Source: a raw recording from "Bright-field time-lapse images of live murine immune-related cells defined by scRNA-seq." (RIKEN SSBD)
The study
The depositors filmed single live mouse cells in bright field (Nikon Ti2-E, 20x objective), then isolated each with an automated cell picker and profiled it by single-cell RNA sequencing, which gave its type. One set covers three cell lines (T cell, leukemia, hematopoietic progenitor); the other covers primary peripheral blood mononuclear cells (CD4+ T, CD8+ T and B cells).

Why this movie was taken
It is one of many recordings in the primary blood set, linking a cell's label-free appearance over time to its sequenced type. This cell was typed as CD4+ T. No treatment, stimulus or control is recorded; medium, temperature and substrate are unknown. Single panel, greyscale transmitted light, one focal plane, no reporter: brightness is optical contrast and depends on focus. 30 frames, 1 min apart, 0 to 29 min. The field is a 32 x 32 µm crop, enlarged 4x (0.08 µm per pixel as shown) with fixed contrast; no frames dropped or averaged. The crop appears re-centred on the cell in each frame (inferred), so travel across the dish cannot be read. Any other cell in view is of unknown type.

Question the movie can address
What do the shape, outline and internal texture of this cell look like over 29 min, and do they change?

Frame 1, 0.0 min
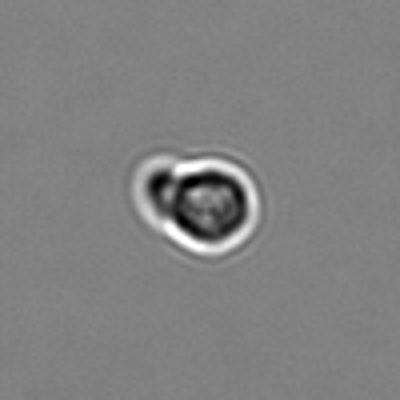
This is a CD4+ T cell from mouse blood, a helper lymphocyte that patrols in a small, compact form until its receptor recognises antigen on another cell. In resting lymphocytes generally, a dense nucleus fills most of the volume, with a thin cytoplasmic rim holding a few mitochondria. Beneath the membrane, an actin-myosin cortex keeps the cell round, and local actin assembly or cortical weakening lets it push out protrusions or blebs. No stimulus is recorded, so the movie probes the cell's spontaneous shape changes and texture, which can be set beside its sequenced type.

The cell already departs from a simple sphere. Its main body is roughly 5 to 6 µm across inside the halo, as expected for a small lymphocyte, and has a sharp, slightly angular edge. The mottled interior probably reflects chromatin and overlying organelles, though focus also shapes this pattern. On one flank sits a broad, rounded lobe with a fainter halo, suggesting that it is thinner or less dense than the body. It is probably cytoplasm pushed clear of the nucleus, as a bleb, a blunt pseudopod or a uropod-like rear. An attached platelet, fragment or small neighbouring cell remains possible. Whether the lobe retracts, moves round the cell or changes shape should help separate these readings.

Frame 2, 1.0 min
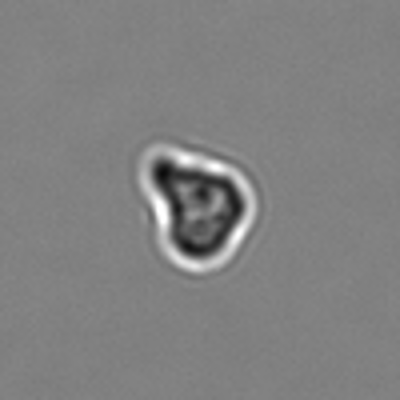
The T cell is actively remodelling its whole cortex, not just one patch. Within a minute the round body and its separate-looking lobe have become one wedge-shaped cell: the flank lobe has narrowed to a blunt, tapered corner, the boundary at its base has gone, and one side now curves inward beside it. The opposite side has straightened, and the body bulges at the end away from the corner. The continuous outline makes an attached platelet or neighbouring cell less likely and favours the lobe being the cell's own cytoplasm.

Actomyosin contraction along the flanks, with yielding or actin-driven extension elsewhere, would reshape a lymphocyte this quickly. The mottled interior has rearranged too, with a distinct dark spot near one edge, so the nucleus and organelles have probably shifted or been squeezed as the outline changed. Rolling or a focus change could contribute, and one frame pair cannot tell whether the corner is a retracting protrusion or a uropod-like rear.

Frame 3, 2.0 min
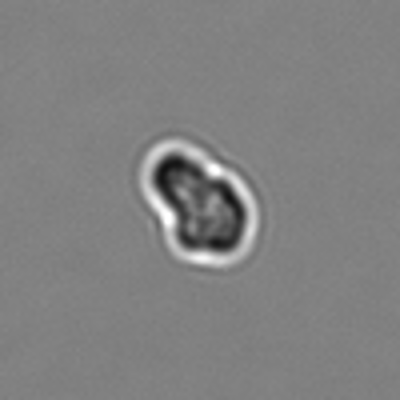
The T cell is pushing cytoplasm back into its tapered corner, which has swollen within a minute into a broad, rounded lobe, while the opposite, bulging end has flattened and gained a shallow notch. This argues against the corner being a protrusion in steady retraction and makes a stable, narrow uropod less likely. The cell is now elongated, roughly 9 µm long, with the lobe nearly 4 µm and the body nearly 6 µm wide; indentations on opposite flanks form a waist where the two meet.

Probably, actomyosin tightens the cortex at the waist and flattened end, and the pressure helps fill the lobe where the cortex yields or actin assembles. In other amoeboid lymphocytes, similar constrictions accompany shape changes during crawling, but travel cannot be read here. The pale mottling now reaches into the lobe and the distinct dark spot is gone, so the contents have probably shifted with the outline, though rolling or focus could contribute. The waist alone is not evidence of division.

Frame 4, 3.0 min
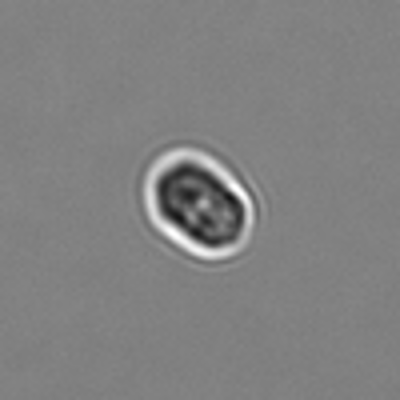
The T cell has relaxed its waist and drawn both ends together, changing from a lobed form to a compact, blunt-ended oval. Its body has shortened from roughly 9 to just under 8 µm, and its widest part has narrowed from nearly 6 to about 5 µm. Both flank indentations and the end notch have gone, leaving nearly straight sides. Losing the waist within a minute argues against a progressing division furrow and suggests a brief, reversible constriction.

Probably, local actomyosin tension at the waist eased while tension became more even around the cortex, pulling the lobe back into the body. The projected area fell by about one-seventh, so the cell may have become thicker out of plane rather than lost volume; tilting could also foreshorten it. Two dark patches now flank a bright central spot where the mottling was more diffuse, consistent with nucleus and organelles repacking, though focus could contribute. The remaining elongation shows that the cell has not fully rounded.

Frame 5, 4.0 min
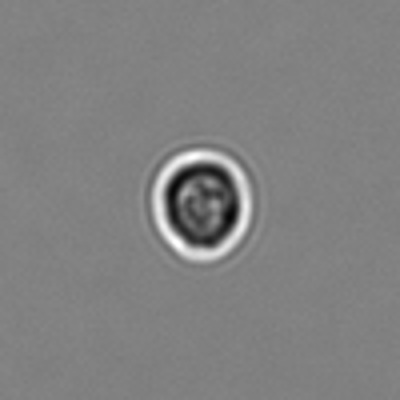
The T cell is continuing to round up, shortening from just under 8 to just under 7 µm while widening from about 5 to nearly 6 µm. The straight flanks of the oval have bowed outward, and no lobe or waist has re-formed. The projected area is almost unchanged, so this minute's rounding mostly redistributes the cell in plane. Two successive minutes of rounding suggest that cortical tension is evening out, probably because polarised contraction or actin-driven protrusion has subsided for now. Rolling or a tilt could also make the outline look rounder, and the change in long-axis direction leaves that open.

The dark rim is now thicker and more continuous, enclosing a rounded, finely mottled centre in place of the earlier two dark patches and bright spot. A more nearly spherical cell would refract light this way, so the rim need not be thickened cortex; the centre is probably mostly nucleus, with focus affecting its texture. One end remains narrower, with a small blunt notch, so rounding is incomplete and some cortical asymmetry probably persists.

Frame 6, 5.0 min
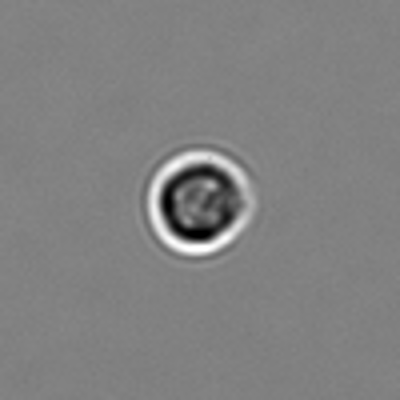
The T cell has broken its rounding with a small new protrusion: most of the body is now nearly circular, about 6 µm across, but one flank tapers to a short, blunt point. The rest of the outline kept rounding, with the long axis shrinking from about 7 µm and the narrow, notched end smoothing out. The lull in protrusion suggested at 4 min was therefore brief or incomplete.

The dark rim is interrupted at the point and the halo fades there, as expected if thin, organelle-poor cytoplasm is pushing out beyond the nucleus. Probably, local actin assembly is pushing the membrane, or pressure is forcing cytoplasm through a weakened patch of cortex; the tapered shape fits a simple spherical bleb less well. A rolled-up remnant of the earlier narrow end remains possible. The inner mottling has rearranged too, consistent with rotation or internal movement, though focus could contribute.

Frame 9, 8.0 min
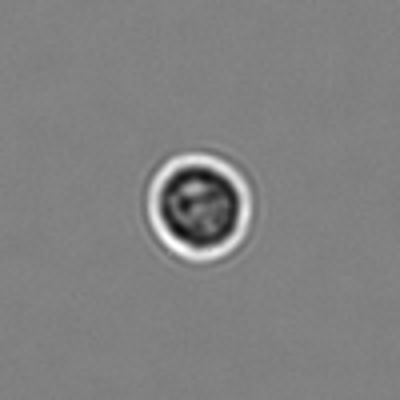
The T cell has lost its short protrusion and settled into a compact, nearly circular form about 6 µm across. The point first broadened into a low, blunt corner, then disappeared as the body became slightly diamond-shaped and lengthened across the old protrusion axis, before evening out. The rim and halo now close over the former gap, as expected if the thin cytoplasm was drawn back into the body. Probably, local actin assembly stopped and the contractile cortex was restored there, though the cell could instead have rolled the point out of view.

Shape changes are now much smaller than the early lobes and waist, but the shallow corners that came and went suggest continuing weak, uneven cortical tension. The interior still rearranges from minute to minute, now with a dark spot beside a pale patch. Turning of the cell or organelle movement over the nucleus could do this, with focus contributing; the texture does not identify either structure.

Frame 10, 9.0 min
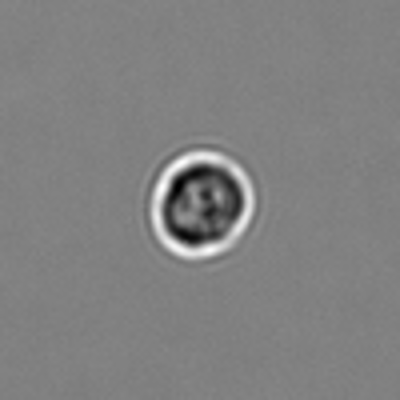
The T cell stays compact, about 6 µm across, with no new lobe or point, so its quiet phase continues. It is not perfectly round, though: one flank has flattened, with a very shallow dent at the end of the flattened stretch, and the outline is now slightly oval. This fits weak, uneven cortical tension, probably a little more actomyosin pull or less outward pressure along that flank, but slight turning of an already asymmetric cell would look the same.

The interior changed more than the outline. The single dark spot beside a pale patch has given way to two small dark spots near the centre, and the dark rim is now heavier on the side away from the flattened flank. Such a large texture change with so little reshaping makes squeezing of the contents a less likely cause here and favours turning of the cell or movement of organelles over the nucleus, although a small focus shift could also contribute.

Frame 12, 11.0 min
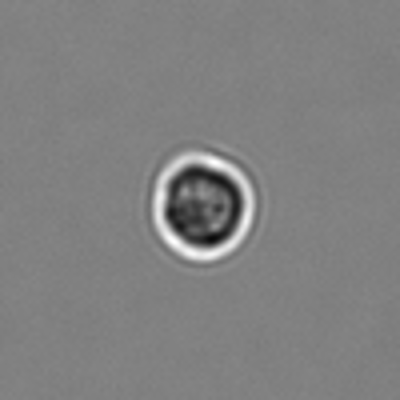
The T cell stays compact, about 6 µm across, but its cortex has not settled into a fixed shape. It first became a rounded polygon with several shallow corners. One end then bulged into a low, blunt shoulder beside a newly flattened, slightly dented flank, while the flank that was flat at 9 min rounded out. Probably, weak actomyosin tension is shifting around the cortex, with one patch relaxing or yielding as another tightens. Turning could also carry an existing flat side to a new position. The halo is fainter beside the shoulder, which may mean slightly thinner cytoplasm there, but no distinct protrusion has formed.

The two central dark spots gave way to a dark band, then to one small spot near the edge opposite a diffuse dark patch. With so little change in size, this again fits turning or organelle movement over the nucleus better than squeezing, though focus could contribute and no single structure can be followed between frames.

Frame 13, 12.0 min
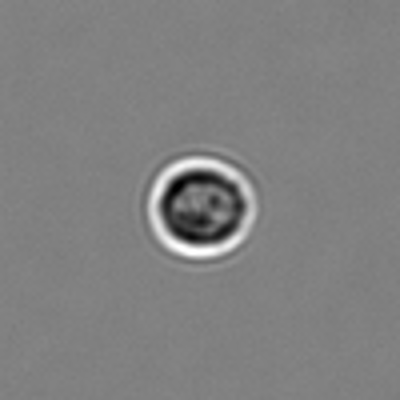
The T cell is still shifting its cortical tension without making a distinct protrusion. Within a minute the shoulder has smoothed away and a neighbouring flank, rounded at 11 min, has drawn out into a low, blunt corner, leaving the cell slightly oval at about 6 to 7 µm long. The halo fades at this corner, but less than at the 5 min point and little more than such a sharp bend in the outline would cause by itself. Thin cytoplasm may be pushing out where the cortex yields or actin assembles, though a simple angle in the cortex would look similar. A shallow dent beside it may mark a tighter patch.

The interior is more continuous than before: a small dark spot and a broader dark patch both seem to persist from 11 min, shifted together by roughly 30 degrees in the same rotational sense. This fits a partial turn of the nucleus or contents. Because the new corner does not match an old feature carried round by that turn, simple rigid rolling is less likely to explain the whole change, though out-of-plane tilt or focus could contribute.

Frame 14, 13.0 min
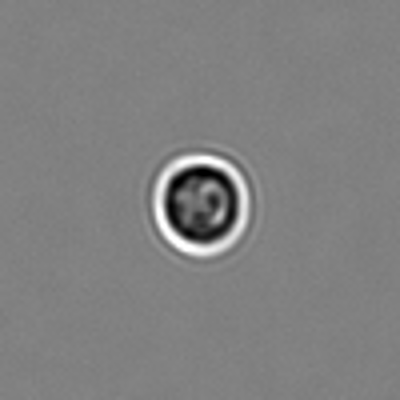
The T cell has drawn its low corner back into the body within a minute, so that outgrowth was short-lived and did not become a stable leading edge. The former long axis has shortened by about 1 µm, to just under 6 µm, while the cell has widened across it only to just over 6 µm and its neighbouring dent has smoothed out. The projected area fell by about 7%, to the smallest so far, and the rim and halo strengthened nearly all round, as expected if the cell rounded up and became taller, though focus could also sharpen them. Probably, actin assembly at the corner ceased or the cortex regained tension, pushing contents sideways and out of plane.

The small dark spot remains on the same side, now larger and flanked by two bright arcs, while the broad dark patch has shrunk to a compact area near the edge. The spot's persistence makes a large roll less likely as the reason the corner vanished. Local repacking or a slight tilt fits better, though focus could alter the arcs. The partial turn suggested at 12 min has not clearly continued.

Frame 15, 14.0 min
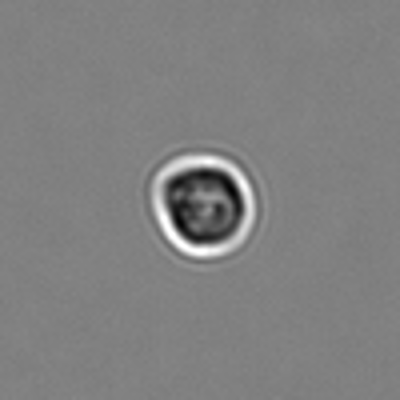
The T cell has ended its brief return to a rounder form by pushing out another low, blunt corner within a minute, stretching that axis to just under 7 µm. The flank beside the corner has straightened, so the cell is now asymmetric. Probably, cortex at the corner is yielding or assembling actin while actomyosin tightens the straight flank, the same short push-and-withdraw pattern as before. This corner lies almost opposite the 12 min one, while the small dark spot has stayed on its own side, so a different patch of cortex has probably been used.

The halo is weaker at both the corner and the opposite end, and the dark rim is thinner and greyer overall. With a slightly larger projected area, this fits a cell that has become a little flatter, though a focus shift could also soften the rim. The small dark spot persists, shrunken and moved back slightly against the sense of the earlier turn, while the bright arcs beside it have given way to a pale band and central spot. The spot's persistence again argues against a large roll and favours local reshaping with repacking of contents.

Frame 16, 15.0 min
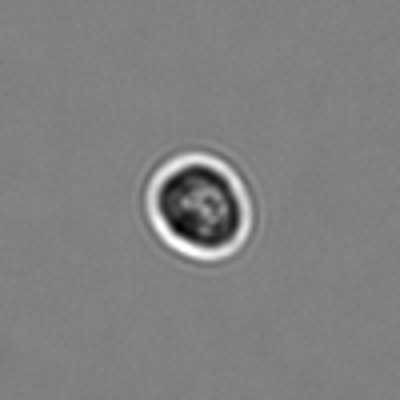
The T cell has blunted its corner without withdrawing it: the point has spread into a broad, rounded end, while the long axis stays just under 7 µm. This differs from 13 min, when the corner's loss shortened the cell. Probably, the cortex is now yielding over a wider area, or focused actin assembly has ended without contraction pulling that end back. The opposite end has filled out too, making the cell a more symmetrical oval with a few shallow angles. The straight flank persists, so actomyosin tension there may have lasted for at least a minute, and the opposite flank has also flattened.

A broad dark patch has gathered beside the straight flank, and bright arcs again surround the small persistent dark spot. The interior pattern has turned by roughly 35 to 40 degrees, whereas the cell's long axis has kept its direction to within a few degrees. That fits contents turning beneath the cortex better than the whole cell turning rigidly, although reshaping could offset a turn of the outline, and repacking and focus could also alter the texture.

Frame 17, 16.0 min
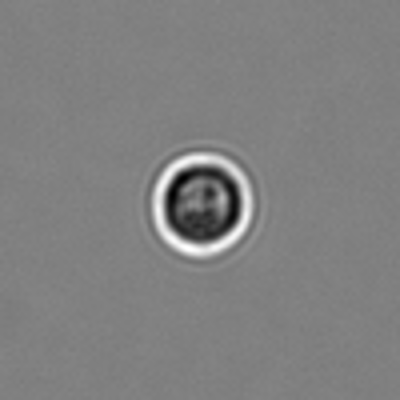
The T cell has withdrawn its broad end and rounded up within a minute. Its long axis has shortened from just under 7 to about 6 µm with little change in width, and the straight flank has bowed outward. The broad end was therefore also short-lived, and the straight flank was not a lasting contractile zone. Probably, actomyosin tension has evened out around the cortex. The projected area fell while the dark rim became thicker and more even, as expected if the cell became taller and more spherical, though focus could also strengthen the rim.

The small dark spot persists, now larger, and the broad dark patch has become more diffuse. Both have moved round the centre in the same sense by roughly a tenth of a turn, strengthening the case that the contents, or the whole cell, rotated. In-plane turning alone cannot round an oval, so reshaping or a tilt toward an end-on view must accompany it; the spot's persistence makes a large tilt less likely.

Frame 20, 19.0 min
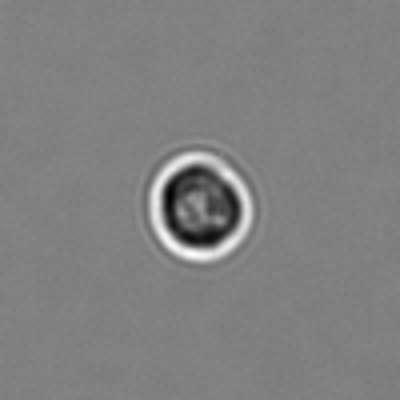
The T cell stayed round only briefly before weak cortical asymmetry returned. One flank straightened at 17 min, then was only faintly flattened at 18 min, when the cell was almost circular with shallow corners. By 19 min a very shallow dent, only about 0.1 µm deep, lay on or near that flank with a blunt shoulder beside it, and the cell had lengthened slightly, from about 6.3 to 6.6 µm. Probably, actomyosin is tightening that flank while neighbouring cortex yields, although loss of outward pressure there could also form the dent. No distinct protrusion has formed.

The interior changed faster than the outline: a curved dark band gave way to two central dark spots, then to a pale centre with a dark patch and a small bright spot to one side. Up to 18 min these changes weakly fit the earlier turn continuing in the same sense at roughly 35 degrees per minute, but each match is poor, and by 19 min none remains. The flattened stretch also faces a little further round in that sense at 19 min than at 17 min, so turning of the whole cell cannot be separated from movement of the contents beneath the cortex; tilt or focus could contribute.

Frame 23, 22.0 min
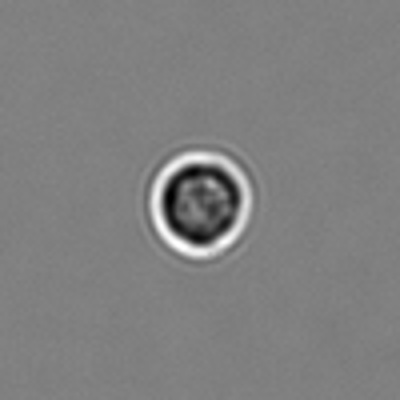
The T cell has released the dent and returned to a compact, nearly round form, so this slight inward pull was as reversible as the earlier outgrowths. The dent filled first: by 20 min that flank was only gently flattened, the shoulder beside it had broadened, and the cell looked like a rounded triangle. By 21 min the corners had softened into an almost circular outline, and by 22 min the cell measured about 6.2 by 6.4 µm, with one end slightly tapered. Probably, local actomyosin tension relaxed and spread more evenly round the cortex, while internal pressure pushed the flank back out.

The interior kept changing after the outline had nearly settled. Two distinct dark spots stood out at 21 min; a minute later two fainter dark areas lie at about the same spacing, both moved roughly 60 degrees round the centre in the same sense, among finer mottling. The contents have therefore probably turned as well as blurred. Similar pairs appeared at 9 and 18 min, so the same organelles or nuclear features may be passing in and out of focus as contents move or the cell tilts, but their identity cannot be established.

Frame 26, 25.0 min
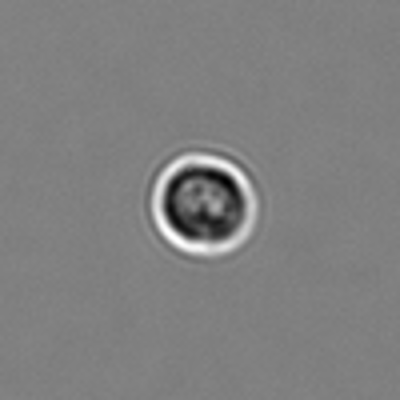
The T cell has gone through another brief bout of uneven cortical tension and is again a compact oval. By 23 min two flanks had sunk into very shallow dents, about 0.1 µm deep, and one end had broadened beneath a fainter halo, lengthening the cell from about 6.4 to 6.7 µm. A minute later that end had drawn back, leaving a small notch. By 25 min the dents had gone and the cell had widened across its former long axis, to about 6.5 by 6 µm, but the notch remained as a shallow inward bend with a break in the dark rim. Probably, actomyosin tightened the dented flanks and pushed contents toward a yielding end, then tension shifted and spread, with one small patch still held in. No distinct protrusion formed.

A dark spot, prominent at 23 min, seems to persist at 24 min with a fainter partner, both moved by roughly 20 to 40 degrees in the same sense, and to fade by 25 min, when a darker patch lies nearer the centre. The modest turn favours local reshaping over a large roll as the cause of the change in long axis, though the fading could reflect repacking, slight tilt or focus.

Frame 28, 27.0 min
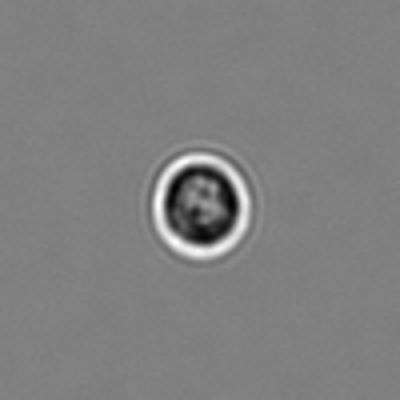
The T cell has swapped its axes without losing its compact form. It became almost circular by 26 min, then by 27 min narrowed to about 5.9 µm across its former long axis and stretched to about 6.4 µm the other way. A flattened flank, where the dark rim was interrupted at 25 and 26 min, filled out into a smooth, blunt end as the rim closed. Probably, actomyosin tension there eased while the sides tightened slightly, letting pressure round the flank outward; no distinct protrusion formed.

The contents changed mostly in the second minute. A central dark patch beside a bright spot persisted to 26 min, but by 27 min the bright spot had faded and two separate dark spots stood out. If these match the 25 min features, both shifted in the same rotational sense, so turning may have helped swing the axis. The nearly round intermediate also fits reshaping, while tilt or focus could alter both texture and rim.

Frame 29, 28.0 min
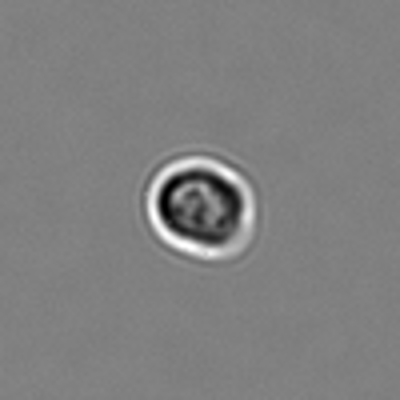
The T cell has ended its smooth, compact phase by pushing out toward one blunt corner, again within a single minute. It has lengthened from about 6.4 to 6.8 µm along a new, oblique axis. The dark rim thins at the corner, and the halo there broadens and fades to a soft grey margin, as expected if thin, organelle-poor cytoplasm extends beyond the nucleus. The flank on one side of the corner has straightened and the other has a shallow dent. Probably, the cortex yields or assembles actin at the corner while actomyosin tightens the flanks, resembling the pushes at 5 and 12 min.

The two separate dark spots have given way to a curved central band, with smaller dark spots near the corner and the opposite side, so the contents have probably repacked or turned. Rotating the smooth 27 min oval in plane could not create the corner and dent, but tilt could reveal existing asymmetry, and focus may alter the halo.

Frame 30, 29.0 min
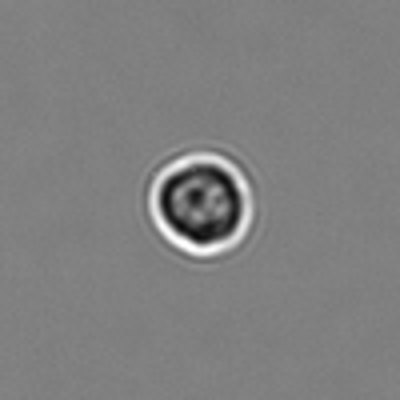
The T cell has withdrawn the thin margin at its blunt corner and become rounder within a minute, so this push was as short-lived as those at 5 and 12 min. The dark body hardly shortened, from about 6.7 to 6.6 µm, but widened from about 5.6 to 6 µm. Measured to include the soft margin, the cell shortened from about 7.4 to 7 µm, and the rim and halo have closed over that site, as expected if thin cytoplasm was drawn back. Probably, cortical tension recovered there. The long axis keeps its direction and a low angle remains at the old corner, so the outline has not simply turned. A smaller point now sits on a neighbouring flank beside a flattened stretch; its dark interior and undimmed halo suggest a cortical angle more than a thin protrusion.

The curved band has given way to one compact dark spot ringed by pale patches, through repacking, tilt or focus.

Over 29 min, the cell made its largest deformations in the first three minutes, then mostly small, reversible ones. It showed no division and held no stable front or rear, though travel remains unreadable. Which cytoskeletal forces drove this cannot be tested without labels.

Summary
This mouse CD4+ T cell is a small lymphocyte. Once compact it is about 6.3 µm across, in line with the roughly 156 fL (about 6.7 µm as a sphere) measured for CD4+ T cells from mouse blood (PMC5532204). In such cells generally, an actin-myosin cortex under tension encloses a large nucleus and a thin rim of cytoplasm. Where the cortex yields or assembles actin, cytoplasm can push outward; where it tightens, the surface flattens or dents.

The cell made its largest deformations first. A broad flank lobe at 0 min merged into a wedge at 1 min, and the cell then stretched into a waisted form about 9 µm long at 2 min. It shortened to just under 8 µm at 3 min and just under 7 µm at 4 min. Afterwards it stayed compact, about 6 to 7 µm across, and made small, reversible changes: short-lived outgrowths at 5, 12, 14 and 28 min, and dents only about 0.1 µm deep at 19 and 23 min. Most came and went within one to three minutes. It neither divided nor kept a stable front or rear. Probably, cortical tension shifted from patch to patch without settling into lasting polarity, but no label reports actin, myosin or tension.

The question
The movie answers this partly: clearly for outline, weakly for internal texture. The outline changed from a body with a lobe (0 min), through wedge and waisted forms (1 and 2 min), to a compact, nearly round cell. It kept fluctuating mildly, with a point at 5 min, near-circles at 13, 16 and 18 min, a very shallow dent at 19 min and a slightly angular outline at 29 min. The interior stayed mottled. Its dark and pale patches rearranged in most minutes, but in some the pattern held still (25 to 26 min) or turned as a recognisable whole. One focal plane cannot fully separate organelle movement, rotation, tilt and focus. Volume and travel are unreadable, and one cell cannot show what is typical of CD4+ T cells.

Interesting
1. The cell became quieter after 3 min. It may have lost polarity, or recovered from handling or settling. The change is clear, its cause unknown. Another CD4+ T cell from the same plate number kept deforming throughout its 29 min, so quietening is not shared by every cell. In collagen gels, too, only 20 to 50% of human CD4+ T cells migrate spontaneously, while others are active only for a time or stay spherical (PMC2276041). Filming many cells from a known time after plating, with and without adhesive ligand such as ICAM-1, would test this.

2. The outgrowths at 5 and 28 min had a halo far fainter than a sharp bend in the outline alone would give, so thin cytoplasm probably extended there; at 12 min the fade was marginal. All were withdrawn within about one to three minutes. They may be failed attempts to polarise, or weak blebs. I am fairly confident of the reversibility, but not of the mechanism. Blebs grow within tens of seconds (PMC9337749), so faster imaging with LifeAct and a membrane marker is needed, together with myosin inhibition. Arp2/3 loss alone would be ambiguous, because in mouse cytotoxic T cells reducing Arp3 itself lowers cortical tension and causes blebbing (PMC7028084).

3. A small dark spot seemed to persist from about 11 to 16 min. The interior pattern turned by about 30 degrees into 12 min, slipped back by 14 min, then turned by 35 to 40 degrees in each of the next two minutes, perhaps continuing to 18 min. A pair of spots turned by about 60 degrees from 21 to 22 min. Between 14 and 15 min the long axis kept its direction, which favours contents turning beneath the cortex. Confidence is moderate for the turning at 12, 15 and 16 min and low elsewhere, because identity was inferred between frames. Three-dimensional imaging with nuclear, mitochondrial and surface markers would show which parts turn.

